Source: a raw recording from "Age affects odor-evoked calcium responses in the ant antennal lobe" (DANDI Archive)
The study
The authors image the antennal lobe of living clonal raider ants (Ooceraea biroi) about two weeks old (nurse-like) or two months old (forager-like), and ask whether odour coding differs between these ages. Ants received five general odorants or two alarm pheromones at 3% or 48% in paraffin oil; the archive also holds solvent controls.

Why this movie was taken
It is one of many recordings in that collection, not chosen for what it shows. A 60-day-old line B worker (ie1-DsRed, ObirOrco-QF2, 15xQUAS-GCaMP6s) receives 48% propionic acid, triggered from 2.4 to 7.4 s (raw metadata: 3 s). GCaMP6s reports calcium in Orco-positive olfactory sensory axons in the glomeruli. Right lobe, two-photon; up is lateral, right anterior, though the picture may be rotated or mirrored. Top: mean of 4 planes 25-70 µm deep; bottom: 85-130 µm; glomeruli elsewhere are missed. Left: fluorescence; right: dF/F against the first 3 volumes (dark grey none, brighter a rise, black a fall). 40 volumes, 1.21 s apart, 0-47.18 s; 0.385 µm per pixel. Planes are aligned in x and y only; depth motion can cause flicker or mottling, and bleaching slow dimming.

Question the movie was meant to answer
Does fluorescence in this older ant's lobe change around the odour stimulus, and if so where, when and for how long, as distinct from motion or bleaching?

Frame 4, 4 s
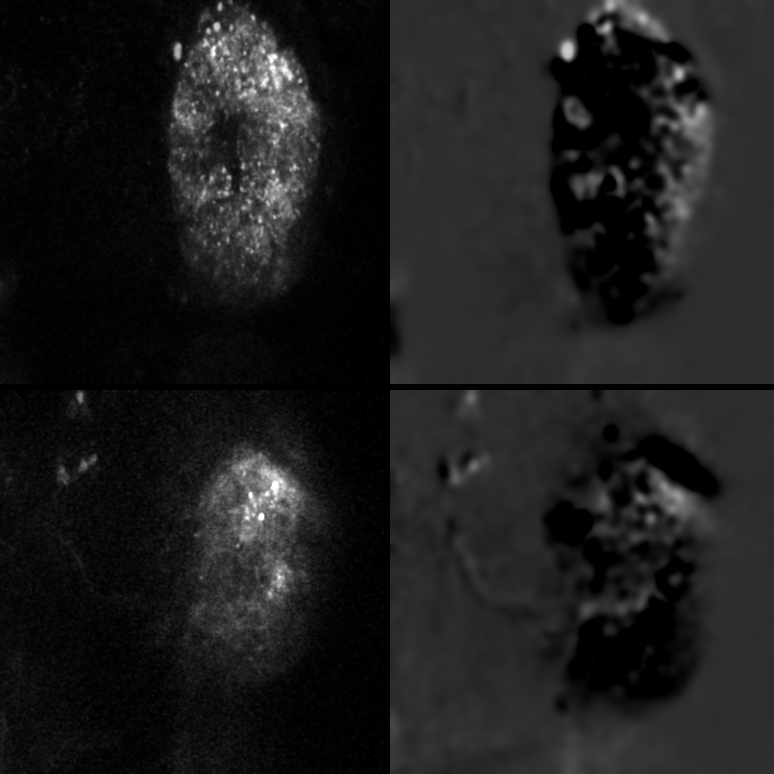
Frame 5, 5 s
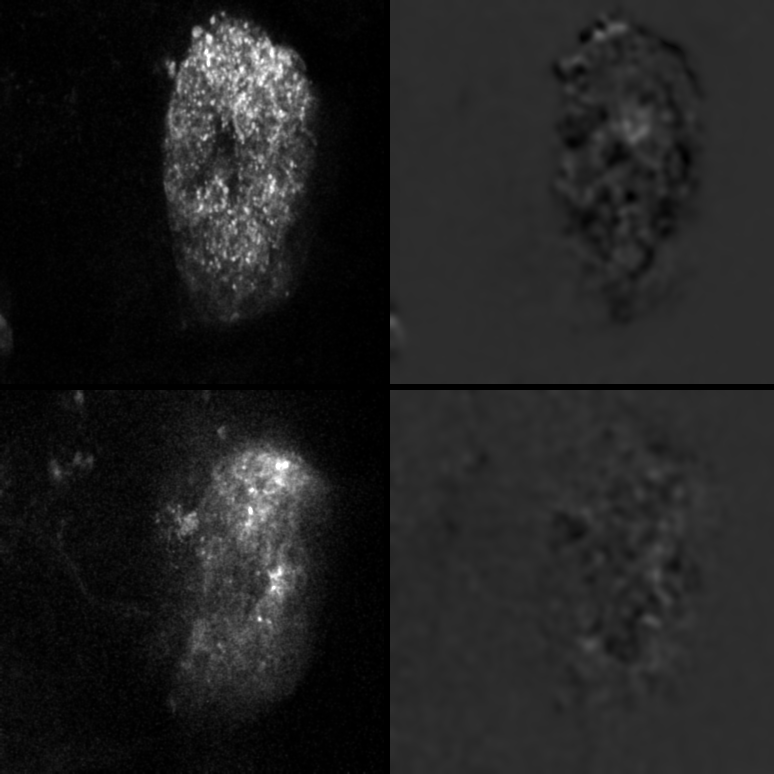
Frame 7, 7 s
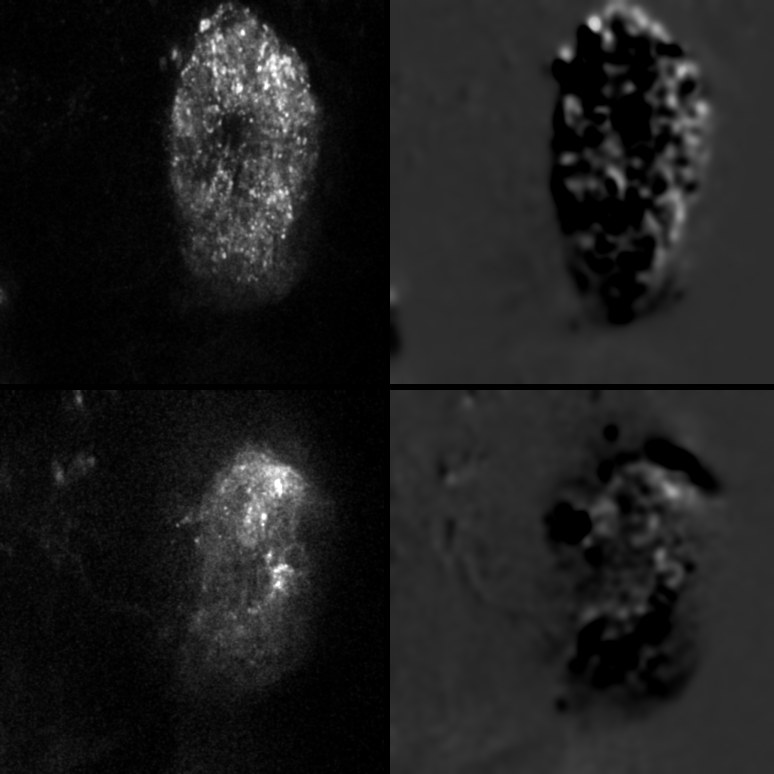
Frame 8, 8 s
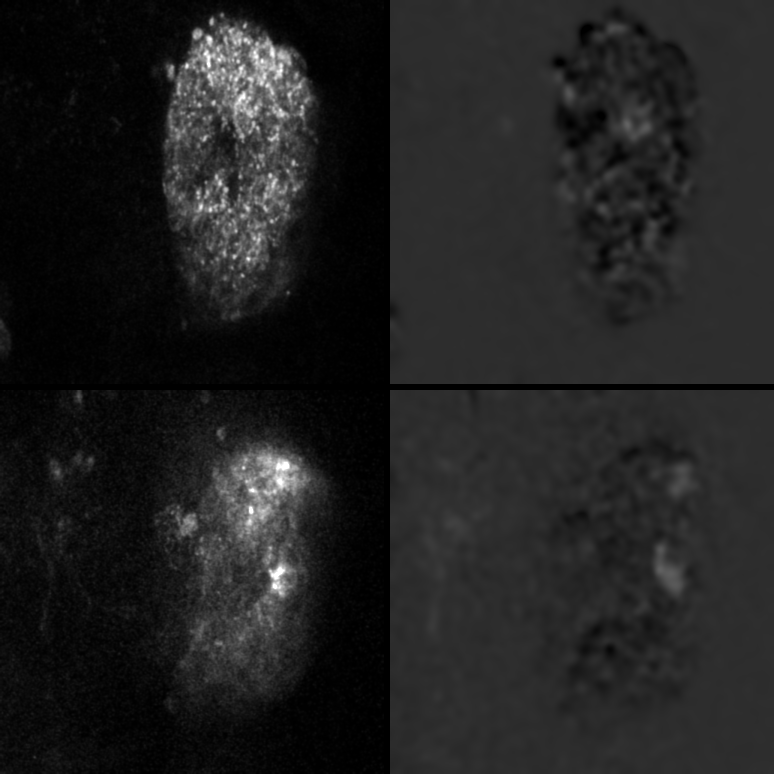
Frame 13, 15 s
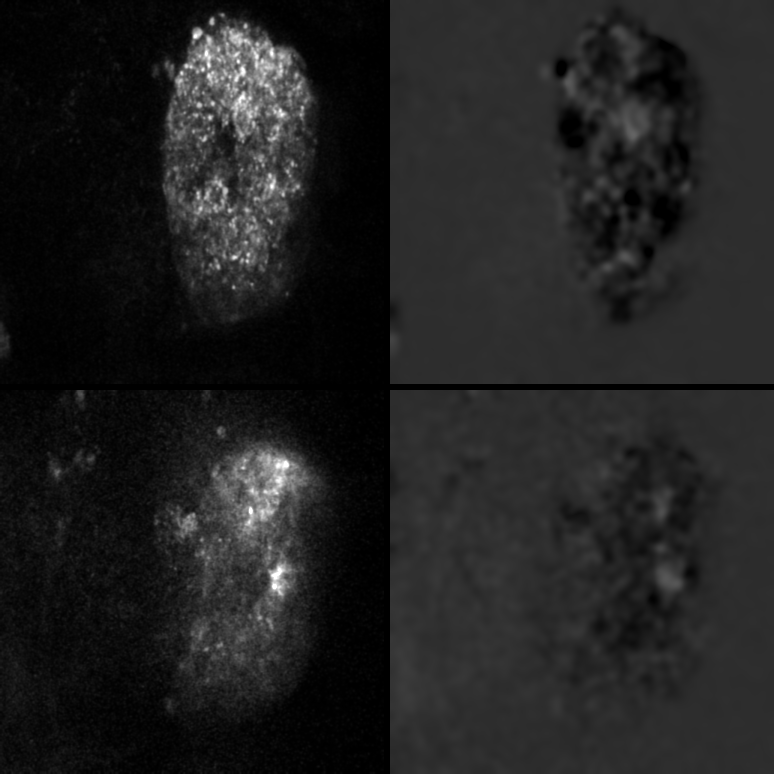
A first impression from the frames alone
One deep glomerulus-sized terminal cluster steps up and holds a plateau that outlasts the nominal odour pulse. Seen: after the lobe returns from the 7 s jolt, this cluster is about 20% above baseline, holds to about 13 s and eases by 15-16 s, while the lobe outline and the separate terminal group stay put and most deep neuropil is flat or dimmer. My earlier notes record the same site rising in this ant's second 48% acid trial and not with oil. Established: GCaMP6s decay alone should be shorter than a plateau of this length. Inference: sustained Orco-positive sensory input to one or a few glomeruli, from lingering vapour or continued firing. It is the clearest stimulus-linked event here, and it is very sparse for a strong stimulus.

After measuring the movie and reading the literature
One glomerulus responds long to acid odour
In one old ant, a single deep smell-processing spot brightened by roughly 15-27% in 2 of 2 propionic acid trials and not in the 1 solvent trial, and stayed raised for about 10-20 seconds after the nominal pulse; why it lasts was not tested.

What is missing comes first. There is no z-registered single-plane trace, no vapour record, and only one oil trial; neither of two other acid-treated ants shows a matching spot, though planes and glomeruli could not be matched. The claim is therefore about one site in one ant: it brightens in 2 of 2 acid trials and 0 of 1 oil trial.

In the main movie the cluster rises between frames 6 and 8 to about 17% and holds 12-17% to frame 14, while its ring and the left terminals are flat or dim. It ranks first of 293 overlapping deep positions, and 16-17% remains after a depth model, against control sd 2.9% and maximum 6.8%. Matching each frame to those in the most similar depth state leaves 16.4%, with 0 of 85 controls as high. The in-site pattern scales rather than changing shape.

Trial 2 shows the same ring-shaped glomerulus rising from frame 6-7 to about 26%. Depth-matched it is 22.4%, but 1 of 72 controls reaches 26.1%, so that test is weaker there. Oil gives 1.2% matched, although the raw site drops to about -23% with depth. Both acid trials have a jolt at frame 4 that oil lacks. Because four planes 15 um apart are averaged, depth motion remains the main rival. A second, weaker strip also rises, most clearly in trial 2, so strict one-site confinement is not shown.

The timing needs correction: the apparent easing is mainly a one-frame dip at frame 16, and signal returns to 8-15% through frame 22. Later motion hides the true end.

What is seen is a lasting, local fluorescence rise. Sensory-axon calcium is the well-supported inference; the cause of persistence is untested. The source Methods state a 3 s delay in redirected air and take peak response from frames 9-14, nearly this plateau. The paper reports propionic acid responses in G4 at both ages, and Figure 4's caption says such time courses are plotted; whether this is G4 is unknown. Acids adsorb in olfactometers, many fly Orco axon responses outlast odour, ant projection neurons can return slowly, and some fly receptors fire for minutes. Outlasting the nominal pulse is thus no evidence of unusual firing.

Nearest known work is the source paper; what is left is a trace for one unidentified site in one ant. It is a probable, ordinary odour response.

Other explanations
1) Depth motion bringing a bright glomerulus into the four averaged planes, about 12%. For: both acid trials have a jolt at frame 4 and oil has none, so movement is itself associated with acid; the oil site ranges from about -23% to +9% from depth change; trial 2 dips to 5-9% at frames 14-15; one trial-2 control exceeds the site after matching. Against: lobe correlation and x/y shift return by frame 8; most neighbours do not rise; the residual survives two depth corrections in the main movie; the internal pattern scales; same sign in both trials.
2) Diffuse background: rises about 7-10 raw units left of the lobe in both acid trials, not with oil. Too small against a site rise of about 100-150. Under 3%.
3) Bleaching or display scaling: wrong sign, fixed contrast. Under 1%.
4) Air-flow or solvent: absent in 1 oil trial only. Under 3%.
5) Within a true response: lingering vapour, tonic firing or sensor decay. Not separable here.

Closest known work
Nearest: PMC11265976 (opened; source). Same dataset; propionic acid activates G4 and a counted set of ROIs; peak window frames 9-14 coincides with this plateau. Left as new: only the trace and duration for this particular, unidentified site in one ant.
PMC5960692 (opened): Drosophila Orco axons, median 27% of responses 'prolonged' beyond a 10 s odour. Differs: species, sensor; propanoic acid gave negative responses in some glomeruli, and most positive responses fell rapidly.
PMC2841603 (opened): Camponotus fellah projection neurons, slow return over seconds, some prolonged tonic responses. Differs: second-order neurons, no acids.
PMC4735300 (opened): Drosophila Or42b firing lasting minutes after 0.5 s of some odorants. Differs: spikes, other ligands.
PMC5579735 (opened): olfactometer adsorption; adsorptive odorants rise slowly and tail, and carboxylic acid recovery depends on pulse duration. Differs: other apparatus.
PMC3499765 (opened, no passage matched, not used). PMC10334690 not available.

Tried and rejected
Measurements against the reading: oil site falls to about -23% with depth, with single frames from -17 to +7% within frames 8-14, so it is a poor depth-matched control; nearest-depth matching in trial 2 left 1 of 72 controls above the site (26.1 against 22.4%) and a wider control sd of 6.1; PCA training frames 24-40 and the matching pool (frames 31-40) may hold residual response or drift; a second strip near (276,108) also rises (+5% main, +15% trial 2), so the response may not be confined to one site; the site dips at frame 16 (main) and 14-15 (trial 2).
Projection/averaging: the panel averages 4 planes 15 um apart, so a depth shift could raise or lower a glomerulus and the responding plane is unknown; averaging would also dilute a one-plane response. It could in principle have produced this, but the scaled pattern and two corrections make that less likely. Only 8 of 33 planes are included, so 'very sparse' cannot be said of the whole lobe.
Bleaching, duplicate frames and clipping checked. Blind search of all six movies puts the site first in both acid trials (z 6.9, 8.3), against max z 2.1 in oil and 1.9 and 2.7 in the deep planes of the two other acid ants. 3% 3-hexanone shows a large rise (up to about 100% raw at (277,68)) amid movement-like change: only a loose positive control.
Not runnable here: single-plane z-registered traces, vapour measurement, more oil or odorant trials in this ant, glomerulus matching.

